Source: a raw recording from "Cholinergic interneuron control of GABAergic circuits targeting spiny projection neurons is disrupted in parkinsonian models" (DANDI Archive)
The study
The authors examine how striatal cholinergic interneurons influence GABAergic circuits targeting spiny projection neurons, comparing healthy mice with Parkinson's disease models.

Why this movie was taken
It is one of many repeated trials collected to compare electrically evoked acetylcholine release between control and model mice; it was not chosen for what it shows. It films striatum in a live 280 µm sagittal slice from a control (wild-type, C57BL/6) male mouse: mouse 3, slice 2, field 1, trial 2. GRAB-ACh3.0, a membrane sensor, brightens when it binds extracellular acetylcholine; imaging is two-photon. Left: fluorescence, fixed contrast. Right: dF/F against the 3 s before the pulse, black -20% to white +150%. The disc is 50 µm across (0.13 µm per displayed pixel); black corners and central dot are unscanned. The clip runs 0 to 9.35 s, 183 frames, about 51 ms apart. A single electrical pulse is logged at 4.95 s, from a bipolar electrode outside the field. Smoothing over 3 frames blurs onset timing; spatial smoothing, heavier on the right, blurs fine detail. Fine flicker is photon noise; motion and bleaching are uncorrected. Bright spots are not identified.

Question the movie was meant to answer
Does sensor fluorescence change around a single electrical pulse in control striatum and, if so, when, where and for how long?

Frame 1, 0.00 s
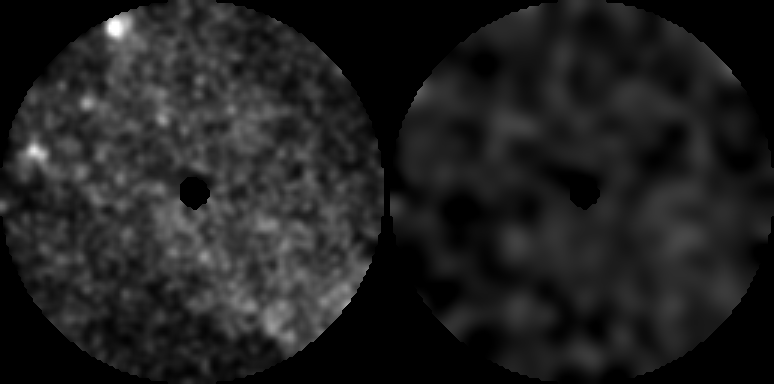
The striatal neuropil in this slice is at rest, almost five seconds before the pulse. Its acetylcholine comes mainly from cholinergic interneurons, only a few percent of striatal neurons, whose dense, branching axons carry huge numbers of release sites among spiny projection neuron dendrites and GABAergic interneurons. These interneurons often fire spontaneously in slices, and acetylcholinesterase normally clears what they release quickly, while muscarinic autoreceptors restrain further release. Released transmitter acts on muscarinic receptors and on nicotinic receptors, including those on dopamine axons and some GABAergic interneurons.

The pulse should depolarise cholinergic axons directly, along with other fibres that could recruit them indirectly. GRAB-ACh3.0 reports extracellular acetylcholine reaching sensor-bearing membrane, not spikes or vesicle fusion themselves.

Now the sensor glows dimly and unevenly across the neuropil, which probably reflects how much expressing membrane lies in each spot; the darker areas may be weakly expressing somata or fibre bundles. The few very bright spots cannot be identified and need not be release sites. dF/F stays near zero, its faint patches within what photon noise would give, so no clear release event is visible. A steady acetylcholine tone would be absorbed into the baseline, so this quiet does not mean acetylcholine is absent.

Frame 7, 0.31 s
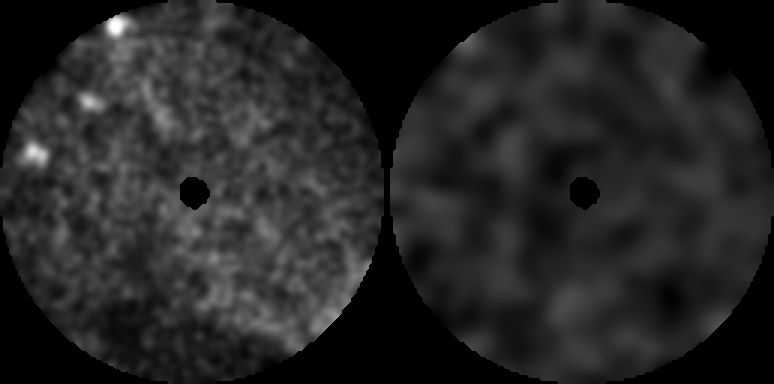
The striatal neuropil stays at rest, with no acetylcholine transient detectable over these 0.3 s. The whole field does brighten together, by about 5%, but areas with little responsive sensor and areas rich in it rise by a similar percentage. Acetylcholine should lift the responsive neuropil most, so this is more likely the recording settling at its start than release. On top of it, small dF/F patches form and dissolve within a few frames without spreading from any point, as smoothed photon noise would.

One small spot among the brighter ones is clearer now than at the start, but it wavers from frame to frame with no matching dF/F rise, so it is not evidence of release.

This quiet does not mean the cholinergic interneurons are silent. In other slice work they often fire a few spikes per second, so some may have fired here. Unsynchronised release, quickly hydrolysed by acetylcholinesterase, could be too small or too steady to stand out from the baseline.

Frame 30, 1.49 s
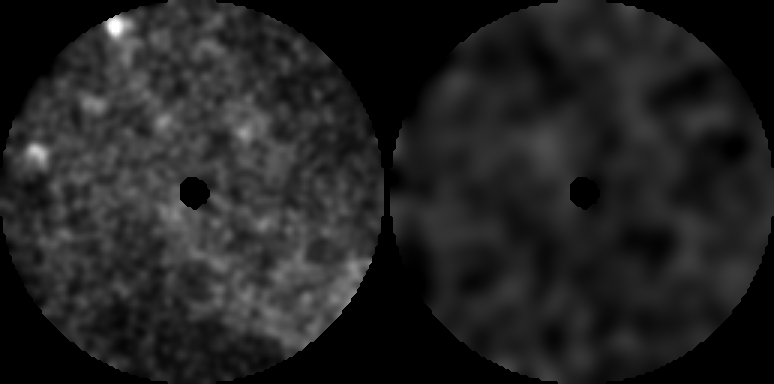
The striatal neuropil stays at rest for this further 1.2 s, with no acetylcholine transient that GRAB-ACh3.0 can resolve. The field-wide start-up brightening sinks from about 5% to 3% by 0.5 s and then drifts down to little more than 1%, a slow slide that bleaching would explain better than falling acetylcholine. Faint dF/F patches keep appearing in new places and are gone within about 0.2 s, as expected of noise. The small spot that looked clearer earlier has dimmed again, so its brief brightening was flicker.

What persists is anatomy: the dim region bordered by brighter neuropil keeps its shape, as expected if sensor-bearing membrane is unevenly distributed.

The dF/F reference comes from the 3 s before the pulse, a window that has not yet begun. Staying within a few percent of it already suggests that average acetylcholine tone and sensor brightness differ little between now and then. Any spontaneous interneuron firing is probably too sparse or unsynchronised here to lift the signal above noise.

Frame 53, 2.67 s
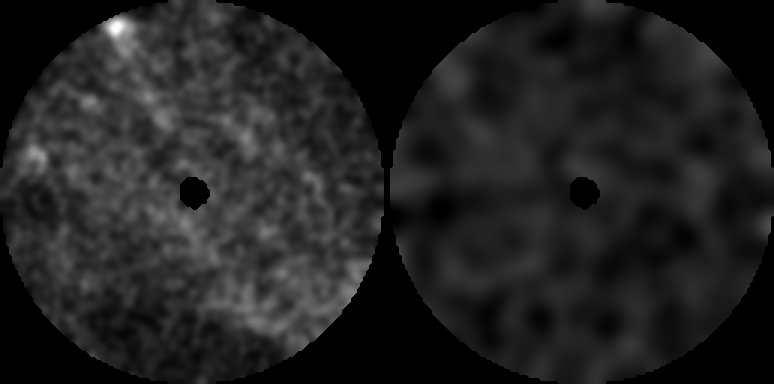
The striatal neuropil remains at rest, with no acetylcholine transient that GRAB-ACh3.0 can resolve. The nearest candidate is a faint, broad dF/F patch at 1.90 s, more than 10 µm across, but it has gone by 2.05 s. Acetylcholinesterase might clear a puff of transmitter that fast, but the sensor itself usually dims more slowly, so noise is the likelier explanation.

A faint line of brighter membrane now runs from the brightest spot toward the middle of the field. Parts of it appear in several frames without a lasting dF/F rise, so it is probably a sensor-bearing process, perhaps a dendrite or axon, rather than a site of release. The other very bright spot is dimmer at 2.67 s, which could be flicker or slight tissue movement.

The 3 s reference window began at about 1.95 s, so any spontaneous cholinergic activity from here until the pulse becomes part of the baseline.

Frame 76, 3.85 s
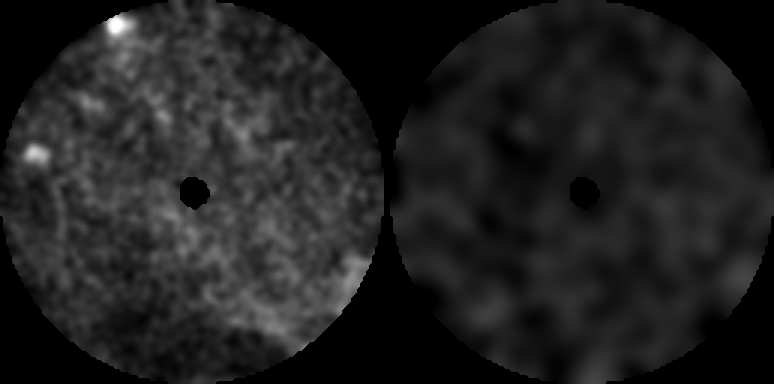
The striatal neuropil is still at rest about 1.1 s before the pulse. GRAB-ACh3.0 shows no acetylcholine transient, since no dF/F patch persists between the sampled moments or spreads. These frames lie inside the reference window, so an average near zero is built in. The informative part is that no rise and slow fade stands out within it, which leaves a fairly flat baseline for the pulse. Synchronous firing of many cholinergic axons would probably have shown, whereas scattered single-cell release could still be hidden.

The second bright spot has regained its brightness without a lasting dF/F rise, so its dimming at 2.67 s was probably flicker or slight movement rather than a change in acetylcholine. The line noted at 2.67 s is now only broken segments, which weakens my reading of it as one continuous process. The large dim region and its brighter border persist, as expected of fixed tissue structure.

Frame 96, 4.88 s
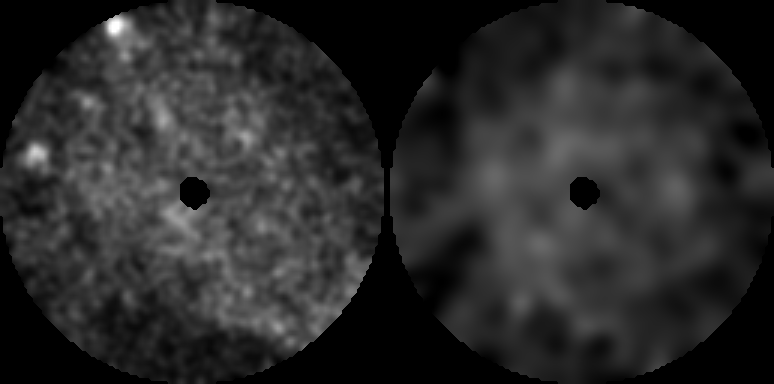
Acetylcholine has probably begun to rise in the striatal neuropil. After staying at baseline through 4.73 s, GRAB-ACh3.0 brightens at 4.88 s in one continuous area tens of micrometres wide, far larger and more coherent than the earlier noise patches. Many cholinergic release sites acting almost together would produce this, rather than a puff from one varicosity.

The frame is labelled about 70 ms before the logged pulse, but the three-frame smoothing can pull in signal from the next frame, so this is most likely the start of the evoked response. A spontaneous synchronous release, or a stimulus artefact, is not yet excluded; persistence with a slow fade would argue against an artefact.

The rise is strongest around the centre and weak at the margins. That need not mark a release hotspot: if the disc was scanned in a spiral, centre and edge were sampled at different times relative to the pulse. The brightest spots do not lead the rise.

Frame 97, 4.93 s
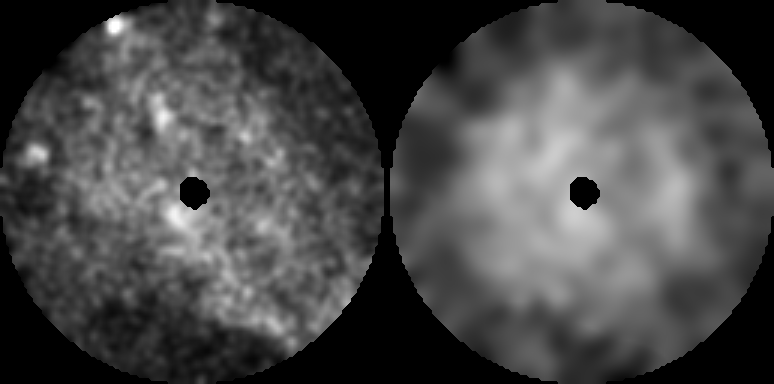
Acetylcholine is now reaching sensor-bearing membrane across most of the striatal neuropil. Within one frame GRAB-ACh3.0 climbs from roughly 25% to about 80-90% dF/F over the central 30 µm or so, and raw fluorescence rises with it. The pulse has probably fired many cholinergic axons almost together, so transmitter from their intermingled varicosities overlaps before acetylcholinesterase can clear it. The growth strengthens the case for evoked release, although smoothing would also spread an abrupt jump over these frames, so true onset speed cannot be read.

The rise is patchy, with stronger dF/F just beside the unscanned centre and in a band nearby, where two spots also brighten in raw fluorescence. These may be membrane close to release sites, but one frame cannot separate that from noise. The two brightest peripheral spots barely change, so they may be poorly responsive material. The margins are rising too, but lag, still consistent with scan timing rather than weaker release.

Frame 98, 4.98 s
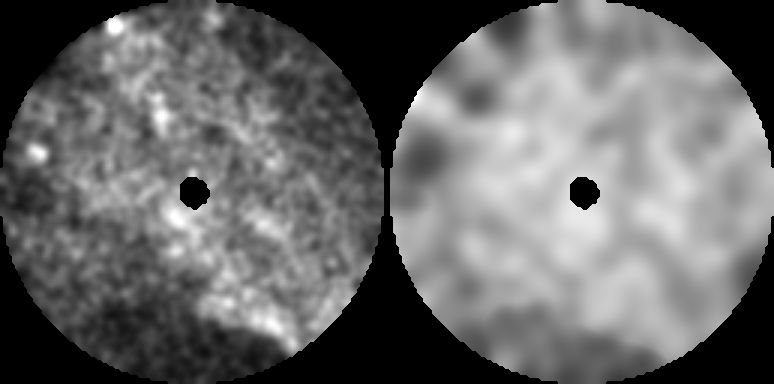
Acetylcholine has now reached sensor-bearing membrane across nearly the whole field. GRAB-ACh3.0 stands at roughly 100-120% dF/F through most of the neuropil, and the margins, which lagged one frame ago, have made the largest jump. Their catching up within about 50 ms favours scan timing over weaker release there or slow diffusion from the centre. The central rise is already slowing, probably because one brief, synchronous release is nearing its peak, though smoothing also shapes this curve.

What stays low now follows anatomy. The large dim region gains only about a quarter as much fluorescence as the bright neuropil beside it, mostly because it starts dim. Relative to its own baseline it rises by about 70%, against nearly 100% around it; the dF/F panel damps dim tissue and makes the gap look larger. A soma or fibre bundle holding little sensor-bearing membrane would fit, with at most modestly weaker acetylcholine. Low dF/F also coincides with the two brightest peripheral spots, which strengthens the reading that they are poorly responsive material, perhaps autofluorescent or internalised sensor. The strong patches beside the centre and in the nearby band persist from the last frame, so local differences in release or sensor responsiveness are more plausible than before.

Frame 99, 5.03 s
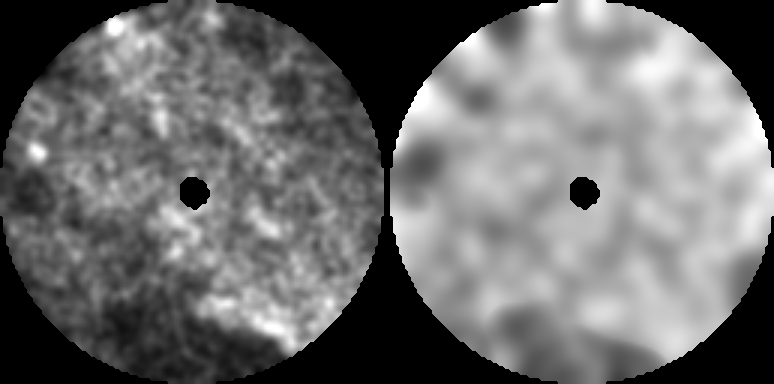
Acetylcholine release across the field has probably passed its peak. Over the central neuropil, GRAB-ACh3.0 slips from roughly 110% to about 95-100% dF/F, while the margins climb to nearly the same level on average, with patches at about 120-145%. Because the centre both rose first and is now falling first, scan timing still explains the sequence better than an outward-travelling wave. The bright marginal patches may partly reflect noise over a dim baseline, so they do not establish stronger release there. A stimulus artefact looks less likely, since the signal has outlasted a brief pulse by more than smoothing alone would readily explain.

The strong patch beside the centre has largely faded into its surroundings, which weakens my reading of it as a lasting local difference; the nearby band persists, but more weakly. The large dim region and the brightest peripheral spots still respond least. Acetylcholinesterase is probably already removing transmitter, but one frame cannot give a decay rate, and sensor unbinding also limits it.

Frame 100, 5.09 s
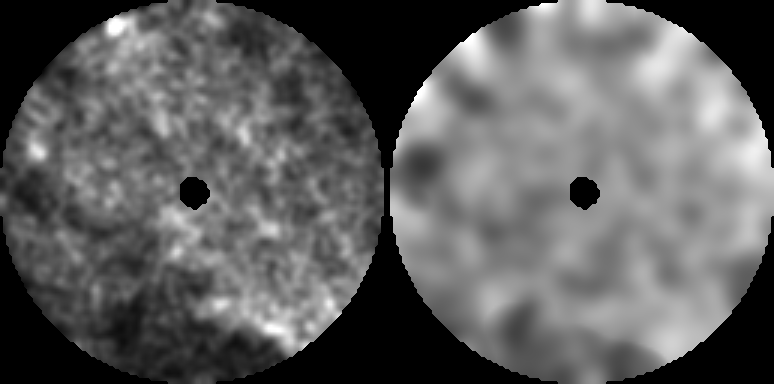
Acetylcholine occupancy of the sensor is now falling across the neuropil, so release evoked by the pulse has probably ended or dropped below clearance. Over the central 30 µm or so, GRAB-ACh3.0 slips from roughly 95-100% to about 75-85% dF/F in one frame, and raw fluorescence dims with it. Nearly all of this area falls together, as expected if acetylcholinesterase, spread through the tissue, removes transmitter everywhere rather than letting it drain from one source.

The margins now fall as well, from about 93% to 79% on average, which leaves them close to the centre; only patches there still stand at about 110-135%. A lag shorter than one frame, as scan timing would give, would account for most of that difference. The large dim region and the brightest peripheral spots remain low. The band noted earlier no longer stands out, so it is poor evidence for a release hotspot.

This early drop is quick for a sensor whose dimming often outlasts the transmitter; smoothing near the peak, or a small artefact riding on the signal, could contribute. Later frames must show whether a slower tail follows.

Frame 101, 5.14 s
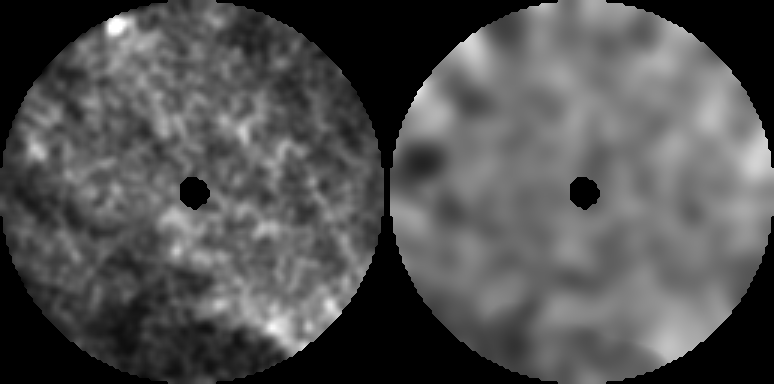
Acetylcholine is still leaving the sensor across the neuropil, and no second wave of release shows. Over the central 30 µm or so, GRAB-ACh3.0 falls from roughly 75-85% to about 60% dF/F, almost as large a step as the last, so a slower tail has not yet appeared. The margins drop just as steeply, to about 62% on average, with some patches at 90-115%. Most of the field is therefore declining in step, with an edge lag that is again shorter than one frame, which fits scan timing better than prolonged local release.

The central signal has lost over 40% of its peak in about 150 ms, more than smoothing would explain. Fast hydrolysis by acetylcholinesterase probably lets the sensor unbind quickly, although a small artefact near the peak is not excluded. This weakens my earlier use of slow dimming to dismiss a brief patch as noise; such patches' small size and scattered positions are the better argument.

The second brightest spot stays near baseline, still unresponsive.

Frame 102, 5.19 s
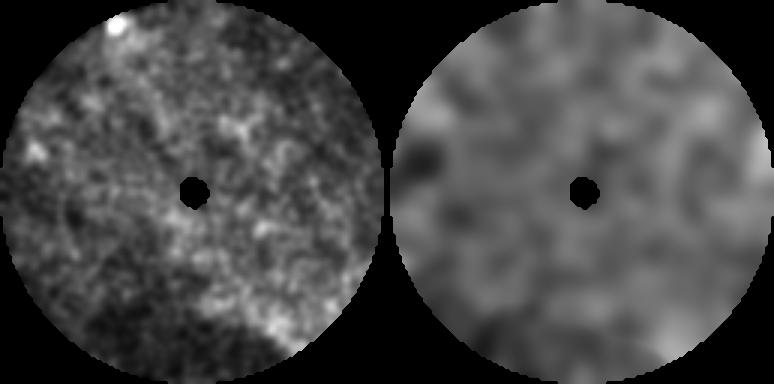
Acetylcholine is still being cleared across the neuropil, and the fall may now be starting to slow. Over the central 30 µm or so, GRAB-ACh3.0 drops from roughly 60% to about 45-50% dF/F, a slightly smaller step than the last. Each of the past two steps removed a little over a fifth of what remained, as expected if loss is proportional to the acetylcholine-bound sensor left. That would suggest a decay time of around 200 ms, though this is a rough estimate from a few smoothed frames, and it combines hydrolysis by acetylcholinesterase with sensor unbinding.

The margins are now level with the centre on average, at about 48%, and the brightest edge patch has dropped to roughly 90%. Its decline argues against sustained local release there. No rebound appears, so any further firing of cholinergic interneurons is too weak or scattered to offset clearance.

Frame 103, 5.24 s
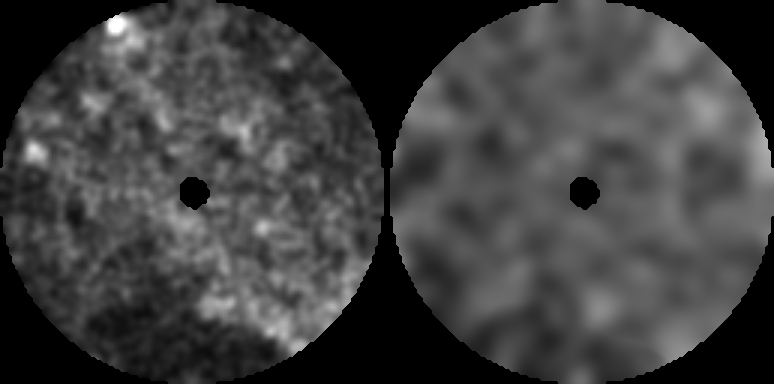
Acetylcholine-bound sensor keeps declining across the neuropil, in smaller steps, as expected if clearance continues with little new release. Over the central 30 µm or so, GRAB-ACh3.0 goes from roughly 45-50% to just under 40% dF/F. That is again about a fifth of what remained, so the roughly 200 ms decay estimate holds for a third step. The response is now well below half its peak but clearly above baseline about 0.3 s after the pulse. A nearly constant fractional loss is what sensor unbinding after acetylcholinesterase has removed most free transmitter could produce, but the curve cannot say which step is limiting.

The margins average the same 38% or so as the centre, with edge patches near 60%, so there is no general prolongation of release at the margins. The field looks more mottled as the shared signal shrinks. New low patches on the side near the second brightest spot are probably noise rather than sites of faster clearance.

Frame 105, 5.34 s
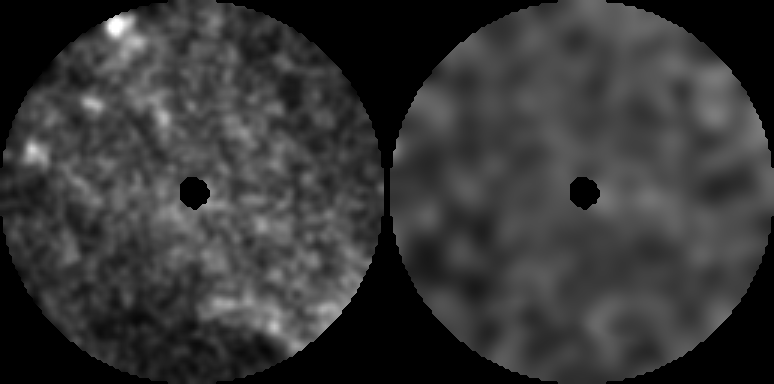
Acetylcholine-bound sensor continues to decline across the neuropil, with no sign of renewed release. Over the central 30 µm or so, GRAB-ACh3.0 falls from just under 40% to about 25-30% dF/F in 0.1 s, and raw fluorescence dims with it. This is slightly less than a 200 ms decay would remove. A slower tail is possible but not yet established, so I cannot tell whether some acetylcholine lingers or the sensor is just finishing its unbinding.

The margins average about 27%, level with the centre. The last bright edge patch fades too, so no local source appears to keep releasing. A low patch near the opposite margin from the second brightest spot lasts through this interval, but changes shape and shares smoothed frames, so it is weak evidence for faster clearance there. The large dim region now differs little from its surroundings in dF/F, as expected once the shared response is small.

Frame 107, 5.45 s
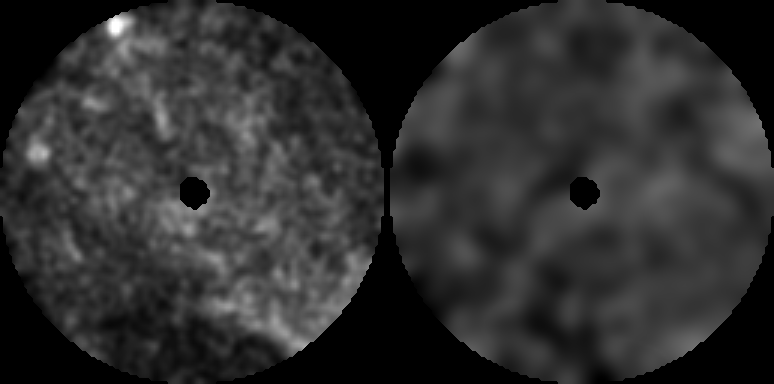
Acetylcholine-bound sensor is approaching its resting level across the neuropil, with no renewed release, about 0.5 s after the pulse. Over the central 30 µm or so, GRAB-ACh3.0 eases from roughly 25-30% to about 15-25% dF/F in 0.1 s. That still fits a decay time of around 200 ms, or slightly longer. A small residual of acetylcholine, or slow unbinding from the sensor, could produce the same remainder, and noise now hides the difference.

The fall is shared across the field, but local patches are now about as large as the remaining response. A low area forms beside the unscanned centre, and the low patch near the margin shifts and weakens, so neither is good evidence for faster local clearance. A slightly brighter area beside the centre lasts through this interval, but smoothed frames overlap too much to call it lingering release.

A short bright segment persists along the line noted at 2.67 s without a matching dF/F rise, modestly supporting a sensor-bearing process.

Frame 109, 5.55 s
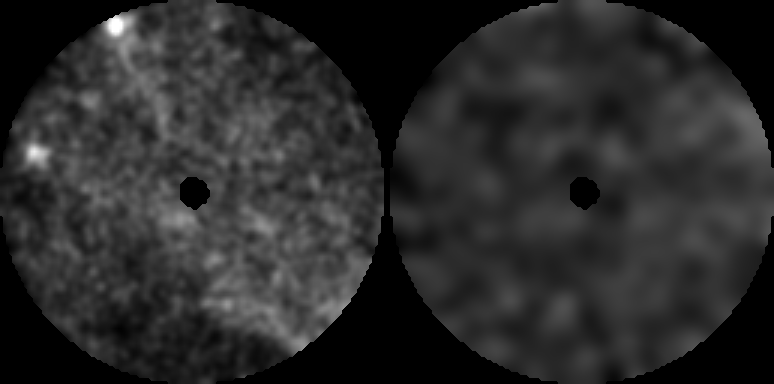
Acetylcholine-bound sensor is nearing its resting level across the neuropil about 0.6 s after the pulse, with no renewed release. Over the central 30 µm or so, GRAB-ACh3.0 eases from roughly 15-20% to about 12% dF/F in 0.1 s. A strict 200 ms decay would have left about 8%, so the later decline is closer to 250 ms. Acetylcholinesterase has probably removed most of the evoked transmitter, leaving the sensor to finish unbinding, but a little lingering acetylcholine would slow the curve in the same way.

One patch at the margin beyond the centre, on the side away from the two brightest spots, stays near 40% while shrinking. It outlasts the usual edge lag, but smoothed frames overlap and baseline there is dim, so lingering acetylcholine is only a weak possibility.

The line from the brightest spot toward the middle is again nearly continuous without its own dF/F rise. Its return in the same place restores some confidence in a single sensor-bearing process, which I had doubted at 3.85 s.

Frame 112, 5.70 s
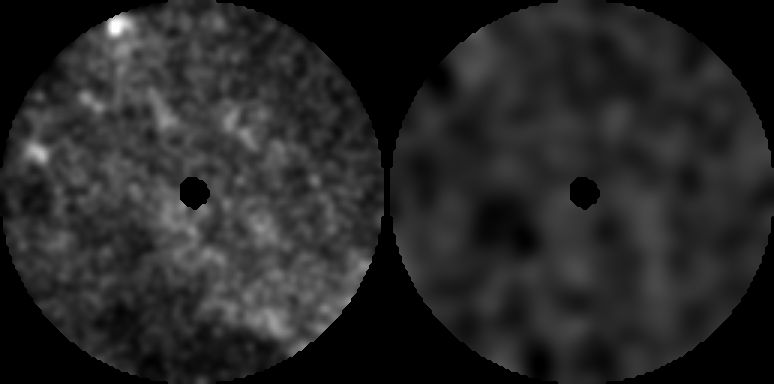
Acetylcholine-bound sensor is still slightly above its pre-pulse level across the neuropil about 0.75 s after the pulse, and no second release appears yet. Over the central 30 µm or so, GRAB-ACh3.0 eases from roughly 12% to about 7-10% dF/F. Averaged over the field this remainder stands well clear of noise, and it is about twice what a 200 ms decay would leave. The decline has therefore slowed, through residual acetylcholine or slow unbinding from the sensor.

The marginal patch that had stayed near 40% fades by 5.65 s, so lingering acetylcholine confined there is now unlikely. A low patch forms on one side of the centre and a faint brighter strip on the other; both span overlapping smoothed frames and are probably noise.

Near the second brightest spot, a rounded dark area several micrometres across has a partial bright rim, clearest at 5.65 s. It may be a soma or fibre bundle bordered by sensor-bearing membrane. Of the line from the brightest spot, only a short segment nearer the middle reliably holds its place, so a sensor-bearing process is likely there but its link to the spot is unproven.

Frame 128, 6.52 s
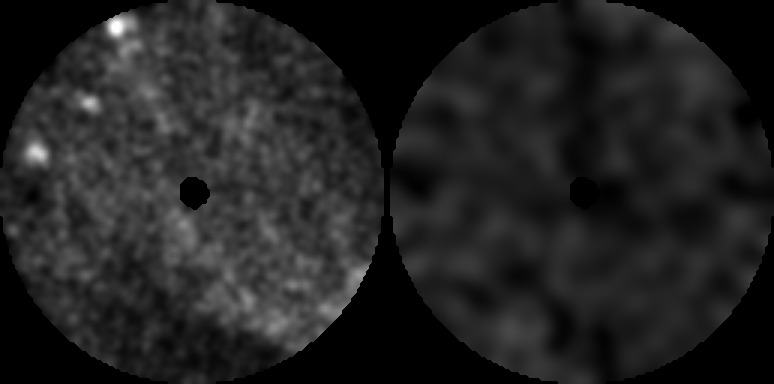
The striatal neuropil does not simply finish its decay: between about 5.75 and 5.95 s, roughly 0.8-1 s after the pulse, a small late acetylcholine signal interrupts the return to rest. GRAB-ACh3.0 had sunk to nearly 8% across the field, edges back up to 9-10%, where the earlier decay would have left about 4%, and falls again to about 2% by 6.2 s and to baseline by 6.52 s. The hump is weak, under a tenth of the evoked peak, but it spans the whole field and is larger in membrane that responded well to the pulse than in the poorly responsive areas, so it probably reports acetylcholine rather than drift or noise.

A little renewed firing of cholinergic interneurons could cause it. In other slice work, one spike in a cholinergic interneuron pauses its neighbours, often followed by faster firing (PMC7547109), and a chance spontaneous volley would look the same. Slowly cleared transmitter would give a plateau more readily than a rise.

Brighter patches near one margin between 5.86 and 6.11 s shift and break up, so they are poor evidence for local release. Parts of the central field may sit marginally below zero at 6.52 s, which noise or bleaching could produce. The small spot between the two brightest ones stands out again in its usual place without its own dF/F rise, which suggests a fixed structure of varying visibility.

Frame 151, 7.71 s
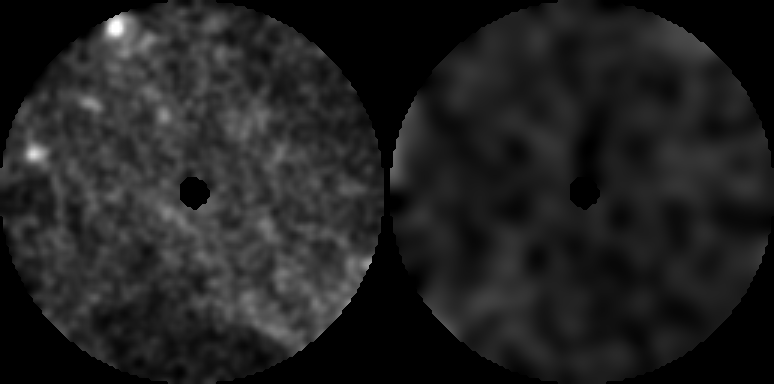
The striatal neuropil is back at rest, and neither further acetylcholine release nor a lasting undershoot is resolvable up to about 2.75 s after the pulse. GRAB-ACh3.0 stays near 0% dF/F, with patches that change place between the sampled moments. The slightly negative areas I noted at 6.52 s do not deepen or hold their positions, so they give no support for a pause in cholinergic interneuron firing, although a small drop in acetylcholine tone could still be hidden. A return this close to the pre-pulse level also argues against much bleaching or lasting sensor change.

A patch at the margin near the second brightest spot brightens only at 7.71 s, where baseline is dim, so it is probably noise unless it persists.

The small spot between the two brightest ones, and a short segment toward the centre, keep reappearing in place without their own dF/F rise, as expected of fixed structures rather than release sites.

